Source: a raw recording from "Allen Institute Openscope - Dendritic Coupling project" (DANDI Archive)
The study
Awake, head-fixed mice, free to run on a wheel, watch Gabor-patch sequences and natural movies while a dual-beam two-photon mesoscope images two depths of a visual area at once. The collection was made to test whether coupling between apical dendrites and cell bodies depends on how well visual input matches predictions.

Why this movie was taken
It is one recording of many, an excerpt not chosen for its content, with movies in their habitual forward direction. Male mouse 690226 (Cux2-CreERT2;Camk2a-tTA;Ai93, 143 days), posteromedial visual area. GCaMP6f in layer 2/3 pyramidal neurons brightens when calcium rises with activity. Left: nominal 42 µm, aimed at apical dendrites (may include upper somata). Right: nominal 171 µm, aimed at cell bodies. Bright cells can ghost at the same spot in the other panel. Clip 0 to 50.11 s, 160 frames, each averaging 3 raw frames (9.5 Hz; about 0.3 s per frame). Movies: 'Touch of Evil' 0.8–9.8 and 10.8–19.8 s, 'flower' 20.8–29.8 s, 'worms' 30.8–39.8 s, 'Touch of Evil' 40.8–49.8 s; blank screen for 1 s between. Recorded running speed 0 throughout. Motion-corrected and denoised by the authors; contrast fixed separately per panel; scale not recorded; orientation may be rotated or mirrored.

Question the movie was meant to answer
Which structures at each depth change brightness, if any, when, and is there any relation to the movies or between the planes?

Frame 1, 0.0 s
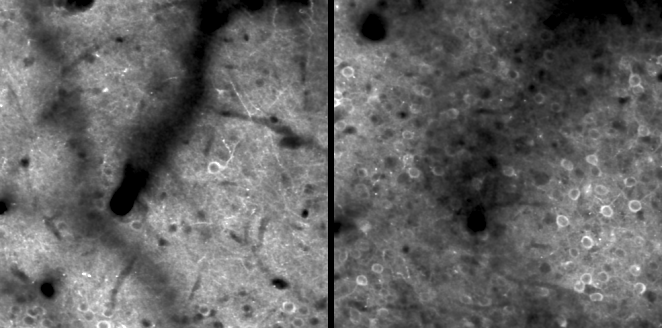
These layer 2/3 pyramidal neurons of a higher visual area are sampled at two levels: their apical tufts near the pia, where feedback and other long-range axons make contact, and their cell bodies below, where inputs combine to trigger spikes. In such cells generally, spikes open calcium channels and can travel back into the dendrites, while dendrites can also produce local calcium signals. The experiment asks how tightly the two compartments follow each other while the animal views movies.

At the shallow plane, GCaMP6f fills a dense felt of fine processes, with a few beaded dendrites standing out. One ring-shaped soma sends out a curving dendrite, and a few more rings lie along one edge, so this plane reaches the top of the cell-body layer. Deeper, many somata appear as rings because the indicator is largely kept out of the nucleus. Blood vessels lack indicator and stay dark; the large superficial one probably also shades the dim tissue below.

The screen should still be blank and the mouse is still. Some somata are brighter than their neighbours, but one frame cannot separate activity from high expression or resting calcium. This is the baseline; dendrites cannot yet be matched to particular deep somata.

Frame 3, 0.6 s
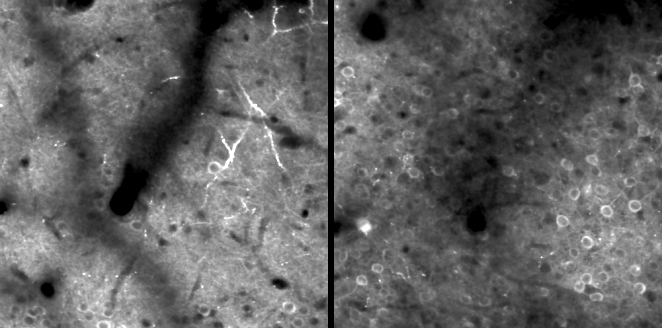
Calcium is rising strongly in a small set of neurons while most of the population stays quiet. In the shallow plane, GCaMP6f brightens over many tens of micrometres of branch, probably: a forked dendrite beside the ring-shaped soma, a long oblique dendrite that dips out of view at a vessel, and branches near the pial vessel. Several were already faintly visible at 0.0 s and keep climbing, so the first frame was probably not a true baseline for them; finer segments below the soma join only by 0.6 s. Such extended signals fit back-propagating spikes or a regenerative dendritic event, but the indicator is too slow to show where they began. The adjoining soma's ring barely changes, so the fork may belong to another cell.

In the deep plane, one soma next to a vessel jumps mostly by 0.3 s, while its neighbours hold steady. It overlaps these dendrites in time, but no link is traceable. The screen is still blank, so the coming movie did not trigger this.

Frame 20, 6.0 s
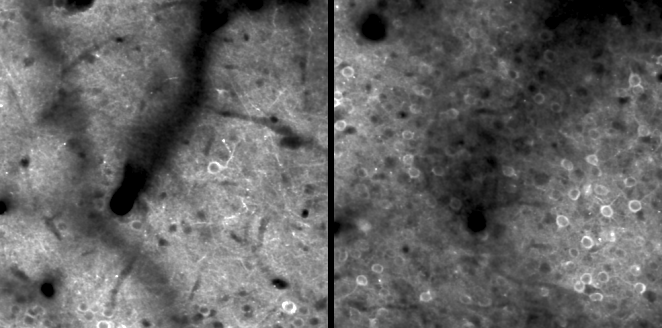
The active dendrites clear their calcium within about a second, and then the whole forked ensemble fires again. The fork, oblique dendrite and pial branches fall nearly to background by 1.6 s, as expected if calcium entry stopped and pumps and exchangers emptied these thin, high-surface processes. They brighten faintly at 5.0 s, reach roughly two-thirds of their first strength together at 5.4 s and fade by 6.0 s. The fine segments below the ring-shaped soma peak about 0.3 s later than the fork in both episodes, so they may belong to a second, linked cell. The ring itself stays steady.

The vessel-side deep soma decays slowly from 0.9 s, brightens again at 4.1 s, probably with a second burst of spikes, and is half down by 5.4 s. The fork is silent at 4.1 s and active while this soma decays, which argues against one cell. A different short, straight dendrite lights up at 4.1 s.

In the dense deep cluster, one soma flares at 0.9–1.3 s and is a ring again by 1.9 s. A soma among the shallow edge rings fires three smaller bursts, at 1.3, 3.2 and 6.0 s. 'Touch of Evil' began at 0.8 s, but one presentation cannot show which of these events it drives.

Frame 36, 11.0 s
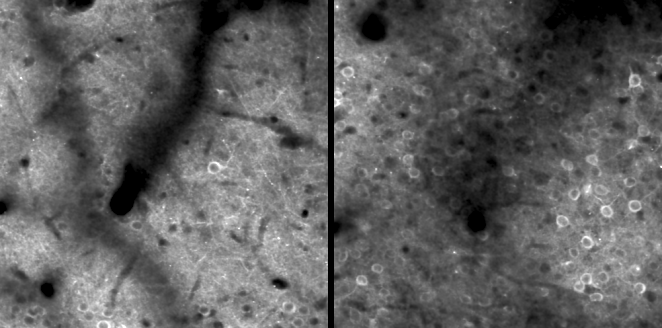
Single deep neurons now take turns producing large, short calcium transients while most adjacent cells stay steady, consistent with sparse spiking. At 6.6–6.9 s the soma in the dense cluster that fired near 1 s flares again, so brightly that its dark nuclear centre is lost, probably to display saturation. Its short proximal processes brighten with it, as expected if a burst of spikes invaded its dendrites. It is a ring again by 7.6 s and near its earlier level by 8.5 s. Two somata at the field edge also brighten at 6.9–7.2 s, with a short shallow segment, and a cell in the shaded tissue follows at 7.6–7.9 s.

A second clustered soma flares at 9.5 s and is back to a ring by 10.1 s. A process running toward the first soma brightens at 9.5–10.1 s along with a small bright cell at its other end. The first soma stays quiet then, so the process probably belongs to the small cell.

In the shallow plane, dendrites near a vessel light at 8.5 s, and another branching set at 10.1 s, with no traceable deep partner. In the blank, a deep cell near the field edge flares at 10.4–10.7 s, and the vessel-side soma rises faintly. These could be responses to the movie ending, but one blank cannot show it. The second 'Touch of Evil' has just begun, without a response across the population.

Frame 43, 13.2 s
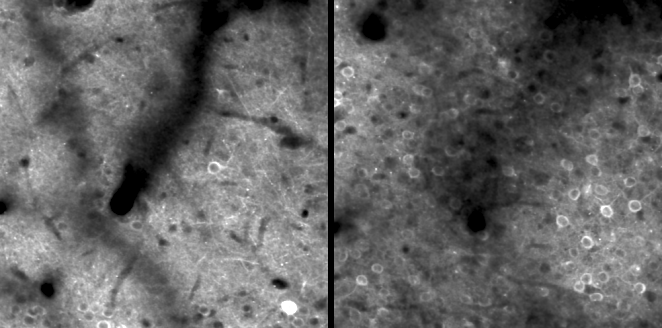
A neuron with its soma in the shallow plane is now firing strongly, so this plane reports cell-body output as well as dendritic calcium. The soma lies among the rings at the edge of the field. It is still a ring at 12.9 s, only slightly brighter than before, and by 13.2 s a saturated disc hides its nucleus. A rise this large within about 0.3 s fits a burst of spikes opening calcium channels. Neighbouring rings hold steady. The deep plane shows only a faint brightening at the same spot, probably an optical ghost.

The same soma brightened more weakly at 3.2 s, which is also 2.4 s into 'Touch of Evil'. A deep cell in the shaded tissue rises at 13.2 s and did so at 3.2 s too. Two cells in different planes that repeat at one moment of the same clip suggest that this scene drives them, though two showings are few.

Earlier, a beaded dendrite some way from the ring-shaped soma brightens at 11.7 s, peaks near 12.0 s and mostly clears by 12.6 s, while that soma barely changes. Small spots beyond the large vessel brighten at the same time, possibly by coincidence. This dendritic event has no traceable connection to the shallow soma that fires a second later.

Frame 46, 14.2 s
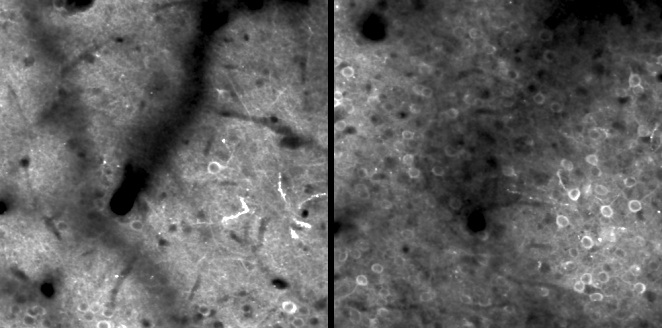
A large, multi-branch calcium event now sweeps part of the apical layer while the shallow soma that fired earlier recovers. That soma stays saturated at 13.6 s, shrinks at 13.9 s and is a ring again by 14.2 s, as expected if its burst ended and calcium was being cleared.

By 13.9 s a bent dendrite below the ring-shaped shallow soma and several branches spreading around a small vessel brighten together, and they become much brighter by 14.2 s; the ring itself barely changes. The synchrony suggests one tuft, or two co-active neurons. The bent dendrite lies where fine segments brightened about half as strongly at 0.9 and 5.7 s with little from its partners, so this is a stronger and more extensive event. The fork is silent now.

In the deep plane, one soma roughly beneath the bent dendrite brightens at 13.9 s. Beaded processes running toward it stand out most at 14.2 s, when its soma has already dimmed. This is the best candidate pairing so far, probably spikes with strong dendritic calcium entry, but no connecting trunk is visible. These branches were quiet at the same point of the first 'Touch of Evil', near 4.2 s, so the scene does not evoke the event reliably.

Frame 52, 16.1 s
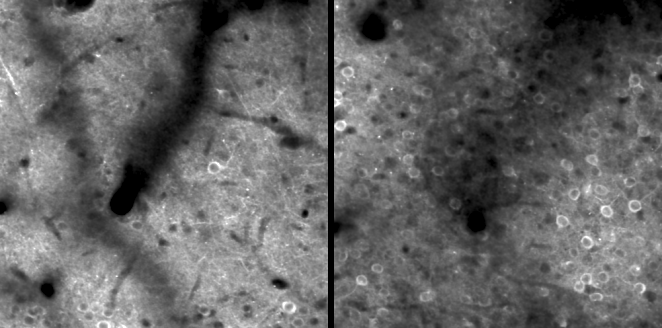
The large dendritic event ends quickly while the shallow soma fires again and new cells take over. The bent dendrite and the branches around the small vessel stay saturated at 14.5 s, drop together by 14.8 s and are nearly gone by 15.1 s. Their shared decay supports one tuft or two tightly co-active cells. The shallow soma becomes a filled disc again at 14.5 s, so its recovery at 14.2 s was only a pause, probably between bursts. Its ring then dims more gradually than the dendrites, as expected from a thicker compartment with less membrane per volume, and it rises slightly again at 16.1 s.

Other processes follow in turn: a straight oblique dendrite at 14.5–14.8 s, then a thin process near the field edge, peaking at 15.1 s. At 15.8 s a dendrite at the opposite edge brightens, and at 16.1 s a deep soma on that side does too. They are probably separate cells, because the dendrite fired at 1.6–1.9 s without this soma and the soma at 6.0–6.3 s without the dendrite.

The deep edge soma and another deep cell active at 16.1 s, together with the shallow soma's small rise, repeat what they did 5.2–5.5 s into the first 'Touch of Evil'. That recurrence makes a response to this part of the clip likely in these few cells.

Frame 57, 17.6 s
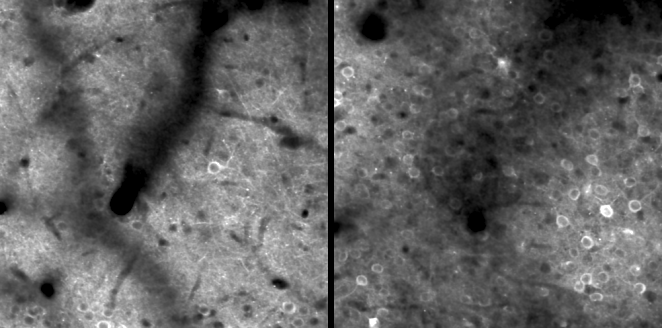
Spiking now moves to deep somata while the apical layer is almost quiet, and several of these cells are repeating what they did in the first 'Touch of Evil'. The edge dendrite and the deep soma that brightened near it both fade over about half a second.

In the dense deep cluster, one soma brightens progressively from 17.0 s until its nucleus is hidden at 17.6 s, probably because successive spikes add calcium faster than it is cleared. A soma at the field edge climbs similarly from 17.0 s and is saturated by 17.3 s. Another, in the shaded tissue, flares with a surrounding halo only at 17.6 s, suggesting a sudden burst that also fills its proximal dendrites, though out-of-focus light could contribute. These three also fired at 6.6–7.9 s. The shaded cell starts 6.8 s into both showings, whereas the clustered soma now peaks about 0.7 s later in the clip than before.

The only clear new shallow event is a short dendritic segment, faint at 16.7 s, brightest at 17.0 s and gone by 17.3 s. It also lit at 6.9 s, so it returns within about 0.1 s of the same point in the clip. A shared visual drive is therefore likely for this small group. No large tuft event accompanies the deep flares, but their tufts may lie outside this thin optical section.

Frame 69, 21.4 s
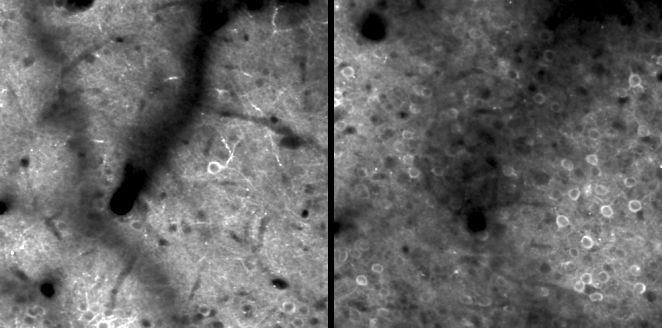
The ring-shaped shallow neuron, quiet until now, fires strongly, probably a spike burst that invades its proximal dendrites. Its soma brightens by 20.2 s and peaks at 20.5 s, together with several radiating processes, including one running away from the forked dendrite. As the soma dims, the fork, oblique dendrite and segments around the pial vessel light together at 21.1 s and are still bright at 21.4 s. The fork lags the soma and stays faint at the soma's peak, so it is probably another cell's branch crossing here, though a later dendritic event in the same cell remains possible.

The fork ensemble was active together at 0.6 and 5.4 s too, which suggests one tuft or a recurring ensemble. One earlier episode preceded any movie and the other fell within 'Touch of Evil', so 'flower', which began at 20.8 s, is not required to evoke it. Fine branches among the edge rings are also bright at 21.4 s.

The deep flares seen at 17.6 s fade, the edge soma slowest; single deep somata then brighten in turn at 19.5, 20.2 and 20.8 s. The one at 20.2 s sits beside the round vessel and starts just after the movie ends. The last is the cell near the field edge that fired in the previous blank, so responses to the end of 'Touch of Evil' are possible. None stands out at 21.4 s beneath the dendritic event.

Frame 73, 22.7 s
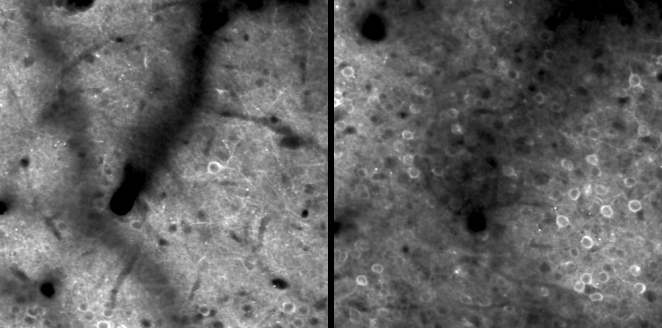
Calcium clears from the shallow branches while the deep plane takes over, first with somatic flares and then with a spread-out event in fine processes. The fork, oblique dendrite and pial segments all drop to less than half by 21.7 s and are nearly at background by 22.4 s. Their shared decay, like their shared onset, fits one tuft or a tightly synchronised set of cells.

At 21.7 s two widely separated deep somata flare abruptly, one below the dark vessel and one at the field edge, as bursts of spikes would produce. Both have largely faded by 22.4 s. A short shallow process brightens alongside them, but lies above neither.

At 22.1 s a long beaded process, several shorter segments and scattered bright points light up together in the deep plane, persist at 22.4 s and mostly fade by 22.7 s. The points are probably branches crossing the plane. This could be one neuron with its soma out of view, or several co-active cells; neighbouring somata stay steady. 'Flower' is playing, and the clustered, edge and shallow cells that fired in both showings of 'Touch of Evil' are silent, so their activity is not a response to any moving picture.

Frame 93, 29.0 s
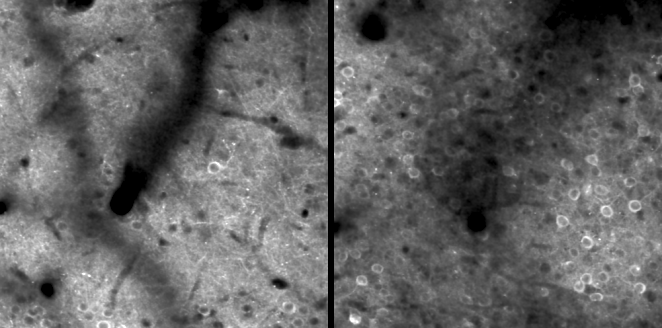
Activity stays sparse: shallow dendritic events alternate with short flares in single deep somata, even late in 'flower'. By 24.9 s several separated branches on both sides of the wide, blurred superficial vessel are bright together, and by 25.8 s they have largely faded. They could be one tuft whose connections leave the thin plane, or co-active cells.

A different branching dendrite at the field edge is bright at 26.8 s and gone by 28.0 s. A deep soma roughly beneath it is quiet at 26.8 s but flares with a short process at 28.0 s. This offset could mean a dendritic signal without a somatic burst, but more likely they are unrelated cells.

Other deep neurons act in turn: one in the shaded tissue at 25.2–25.8 s, two nearby cells at 26.8 s, and one at the field edge at 29.0 s. One of that pair, at the margin of the shaded tissue, also brightened at 22.7 and 24.0 s before its larger rise near 27 s, so the same neuron is recruited repeatedly at irregular intervals during this movie.

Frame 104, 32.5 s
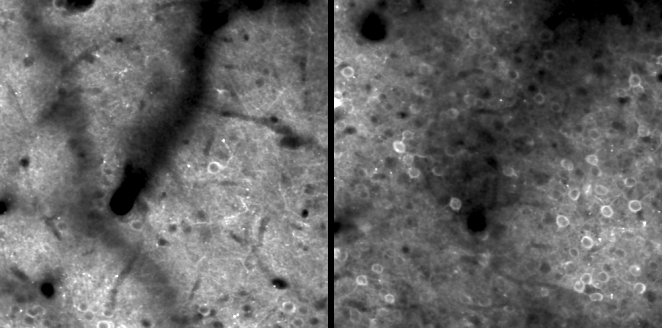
The same apical tuft, or tightly linked set of tufts, that fired near 14 s appears to fire again. By 31.8 s the bent dendrite below the ring-shaped shallow soma and the branches around the small vessel saturate together. They were dim at 31.2 s and have largely faded by 32.5 s. Beaded deep processes roughly beneath light with them, as at 14.2 s, and fade too. The repeat strengthens the link between these shallow branches and the deep processes. The deep soma that flared at 13.9 s stays silent, so it is probably not their cell, or fired too few spikes to show. This event comes about 1 s into 'worms', so a 'Touch of Evil' scene is not required to evoke it.

Earlier, during the blank, the vessel-side deep cell that was active in the opening seconds brightens by 30.3 s and loses half its signal in about 1.3 s. It has no dark nucleus, so the plane probably grazes its soma. Its slow decline fits a thick compartment, or a few continuing spikes. Fine deep processes and a small shallow spot nearby flash with it at 30.3 s and are gone by 30.9 s, as they did at 0.3 s. They could be its own thin dendrites, but they were nearly silent during its 4.1 s burst. By 32.5 s two separated deep somata brighten instead, while most neighbours stay steady.

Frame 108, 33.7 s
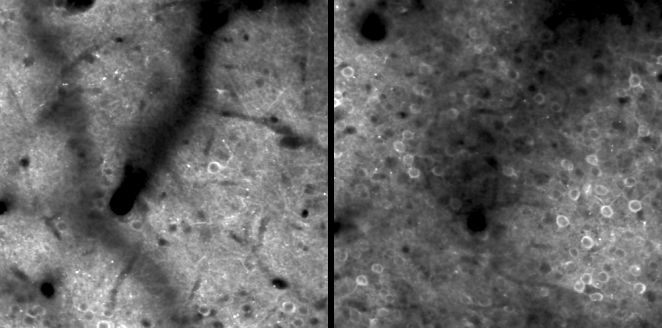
Two deep neurons finish separate firing episodes, each on its own schedule. The soma beside the dark vessel is already past its peak at 32.5 s and is a faint ring by 33.1 s. Meanwhile the other soma, in a small cluster, climbs further and almost hides its nucleus at 32.8 s, probably because more spikes added calcium before the first could be cleared. Thin processes leaving it on two sides are clearest at that moment, as expected if the burst invaded its proximal dendrites. Its ring then dims stepwise and approaches its neighbours' level by 33.7 s, in keeping with calcium clearance and the indicator's own decay once spiking stops. The cells touching it stay steady, so adjacency alone does not recruit them.

The apical layer is nearly quiet: small beads among the edge rings fade by 33.1 s, and no large dendritic event accompanies the flare. Its tuft may lie outside the section or have stayed inactive. 'Worms' continues without a shared population response.

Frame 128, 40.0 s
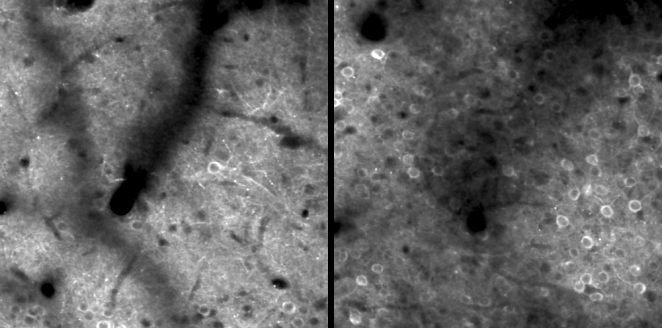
The apical layer is active in two ways: the bent dendrite's tuft returns weakly, and a diffuse set of fine branches then builds up around the ring-shaped shallow soma. At 37.2 s the bent dendrite and the branches around the small vessel brighten together at up to half the strength of 31.8 s, and fade by 37.8 s. This third joint episode supports one tuft or tightly linked cells. From about 38.1 s thin branches beside and beyond the soma rise and stay bright for almost two seconds, longer than the earlier events, probably because several cells or repeated inputs contribute. The soma rises only slightly, and the fork and pial branches are silent, so this is a different set from the one active at 0.6, 5.4 and 21.1 s.

Earlier, three separated deep somata are bright at 35.9 s, one with a short process, and mostly fade by 36.9 s, when a clustered soma becomes a filled disc. That disc is a ring again by 37.8 s, fitting brief bursts.

At 40.0 s, just after 'worms' ends, the deep soma beside the round vessel flares abruptly. It also began at 20.2 s, just after a movie ended, and rose faintly in the blanks near 10.4 and 29.9 s. It is therefore probably tied to the end of a movie or the blank screen. It is not the vessel-side cell of the opening seconds.

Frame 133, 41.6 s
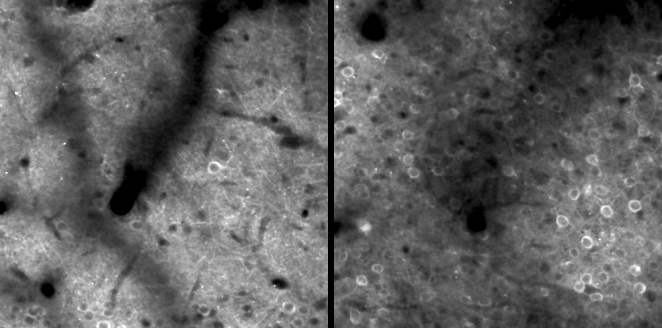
Two deep neurons fire as the screen goes blank, while the diffuse shallow event ends. V-shaped branches beyond the small vessel peak at 40.3 s and drop by 40.7 s; the fork of earlier episodes remains silent and the ring-shaped soma barely changes. Beads on the far side of the large vessel light at 40.7 s and largely fade by 41.0 s.

The deep soma by the round vessel is brightest at 40.3 s, still about three-quarters of that at 41.0 s, and well down at 41.6 s. Such a long plateau suggests continued spiking after the first burst. The vessel-side cell beside the edge vessel starts at 40.3 s, peaks near 41.0 s and is still fading at 41.6 s, repeating its slow decay after 30.3 s. The fine deep processes and the small shallow spot seen with it at 0.3 and 30.3 s light again at 40.7 s, which strengthens the case that they belong to it or to a linked cell.

The round-vessel cell has now risen in all four blanks, faintly in two, and the vessel-side cell in three of them, faintly in the first. Offset responses are therefore likely in these two cells, although the vessel-side cell can also fire mid-movie, as at 4.1 s. 'Touch of Evil' restarts at 40.8 s without a response across the population.

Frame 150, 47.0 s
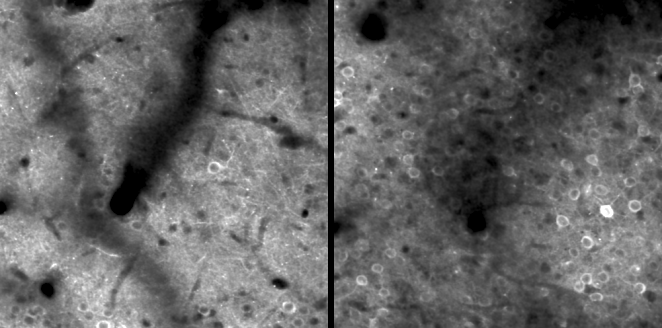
The third 'Touch of Evil' recruits some of the same neurons at the same points as the first two, so part of the sparse activity is probably visually driven. A soma among the shallow edge rings is a saturated disc at 43.2–43.5 s, 2.4 s into this showing, and a ring again by 44.1 s. It fired 2.4 s into both earlier showings, weakly the first time, and repeats a smaller rise 5.2 s in, at 46.0 s. A deep cell in the shaded tissue rises with it at 43.2 s, as it did at 3.2 and 13.2 s. At 47.0 s the clustered deep soma flares as it did 6.1–6.8 s into the other showings, and the short shallow segment lights beside it in time, as at 6.9 and 17.0 s. None of these cells responded strongly to 'flower' or 'worms'.

At 44.1 s the bent dendrite and its partner branches stay quiet, as they did in the first showing, so their event at 14.2 s was not reliably tied to that scene.

Other dendrites act separately: a short straight segment stays bright from 42.5 to 44.1 s, and crossing branches beyond the small vessel light at 45.7–46.0 s. These are not the V-shaped branches of 40.3 s. The deep cell beside the edge vessel decays until about 46 s, perhaps with residual spiking.

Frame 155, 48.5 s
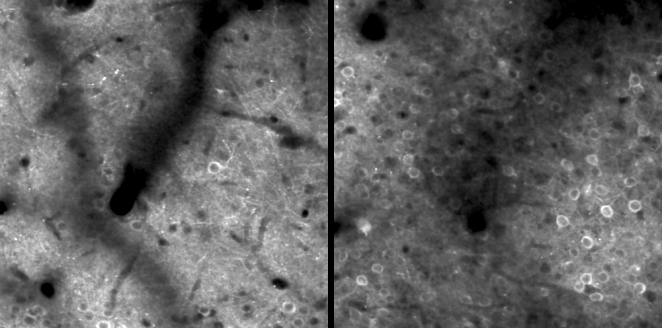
Another neuron repeats its place in the clip. A cell in the shaded tissue brightens at 47.6 s, peaks at 47.9 s and is almost gone by 48.5 s. It starts 6.8 s into this 'Touch of Evil', exactly as in the other two showings, at 7.6 and 17.6 s, which is strong evidence that this part of the clip drives it. Its blurred, filled outline suggests the plane only grazes its soma, and a thin process nearby may be its own. Just before it, the clustered soma regains its dark nuclear centre by 47.3–47.6 s as calcium clears, and a soma at the field edge brightens weakly at 47.3 s, as it did at 6.9 and 17.3 s.

The vessel-side deep cell now fires during a movie. It is only faintly raised at 47.9 s, clearly brighter by 48.2 s and still bright at 48.5 s, while 'Touch of Evil' runs until 49.8 s. Like its 4.1 s burst, this shows that a movie's end is not its only trigger. The fine deep processes and small shallow spot that accompanied it at 0.3, 30.3 and 40.7 s brighten with it again at 48.2 s.

In the apical layer, short beaded branches between the two large vessels are faint at 48.2 s and bright at 48.5 s, with no active soma beneath them.

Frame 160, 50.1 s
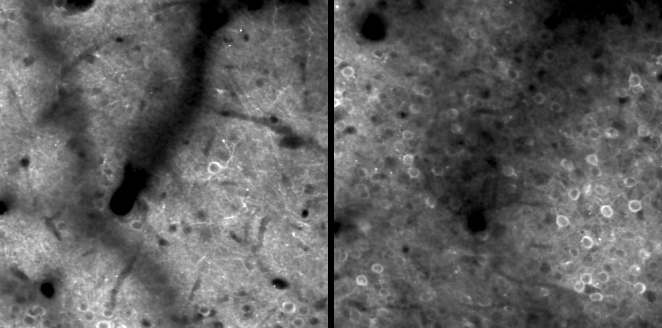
Activity ends as it ran throughout: a few neurons burst in turn while the population stays steady. A deep soma at the margin of the shaded tissue brightens at 48.8 s, saturates at 49.2 s and is a ring again by 49.8 s, fitting a short spike burst followed by calcium clearance. The vessel-side deep cell loses half its signal in about 0.9 s, as after 4.4 s but faster than the 1.6 s after its 0.9 and 41.0 s peaks, so those longer tails probably included further spiking.

At 49.5 s several shallow segments near the small vessel light up just as a deep soma roughly below them flares. The segments mostly fade by 49.8 s while the soma is still bright, as expected if a thin dendrite clears calcium faster, but no trunk proves one cell. Another deep soma rises at 49.8 s, as the screen goes blank, and a second follows by 50.1 s. The cell beside the round vessel is still quiet, but the clip ends only 0.3 s into this blank, too soon to test its offset response a fifth time.

Overall, no movie drives the whole population, but a small set of cells fires at fixed points in all three showings of 'Touch of Evil'. Co-activity between planes is repeated in places but still unproven as one cell.

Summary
Layer 2/3 pyramidal neurons combine inputs on apical tufts and cell bodies; GCaMP6f reports the calcium that enters with spikes or dendritic events. In this stationary mouse, activity stays sparse. Deep somata fire in turn (for example 6.9, 9.5, 17.6, 36.9 and 49.2 s), briefly losing their dark nuclei and becoming rings again, usually within about a second, while neighbours hold steady. The shallow plane also contains somata: one near the edge bursts at 3.2, 13.2 and 43.2 s, and the ring-shaped one near 20.5 s.

Dendritic calcium comes as short, multi-branch events. A fork, an oblique dendrite and pial branches fire together at 0.6, 5.4 and 21.1 s; a bent dendrite with partner branches saturates near 14.2 and 31.8 s and returns weakly at 37.2 s. Thin branches mostly clear within a second, whereas somata often dim more slowly, as expected from their lower surface-to-volume ratio. One deep vessel-side cell fires in the opening seconds and again at 4.1, 30.3, 40.7 and 48.2 s. By 50.1 s most of the population looks as it did at the start.

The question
The movie answers much of it. Dendritic branches and a few somata change at the shallow depth (0.6, 5.4, 13.2, 14.2, 21.1, 31.8 s), and single somata plus some fine processes at the deep one (6.9, 17.6, 22.1, 40.0 s). No movie drives the whole population, but some cells follow 'Touch of Evil'. In all three showings the shallow edge soma fires 2.4 s in, a short shallow segment 6.1–6.2 s in, a clustered deep soma 6.1–6.8 s in, and a shaded deep cell from 6.8 s. They stay quiet or rise only slightly in 'flower' and 'worms'. Across the active structures, repeats of this movie resemble each other (mean correlation about 0.2–0.4), while different movies do not (about zero). A deep cell beside the round vessel rises in all four blanks, a likely offset response. Eye position and arousal are unknown, and three showings are few.

Between planes, the best links are repeated co-activity: the bent dendrite with deep processes beneath it at 14.2 and 31.8 s, and the vessel-side soma with deep processes and a shallow spot at 0.3, 30.3, 40.7 and 48.2 s. Without a visible trunk, coupling remains unproven, and prediction effects are untested.

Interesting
1. The fork, oblique dendrite and pial branches rise and fall together three times (0.6, 5.4, 21.1 s), while the ring-shaped soma beside them barely changes in the first two and leads in the third. This could be one tuft or a linked ensemble, and the events are not tied to one movie. I am confident of the recurrence, unsure of its cause. Sparse labelling with traced morphology would separate these.

2. The vessel-side soma loses half its signal in about 1.6 s after 0.9 and 41.0 s but in 0.9 s after 4.4 and 48.5 s. Residual spiking probably prolongs the longer tails, though saturation, stronger calcium loading or slower clearance is possible. I am fairly sure of the difference; targeted electrical recording during imaging would test the cause.

3. At 4.1 s that soma bursts with hardly any signal in the processes that accompany its other large episodes. In layer 5 cells of primary visual cortex, tuft transients are likewise rarer than somatic ones, probably because low-frequency back-propagating spikes fade with distance [PMC6974354]. The processes here may instead belong to another cell, so confidence is low. Volumetric imaging of whole single neurons would test it.

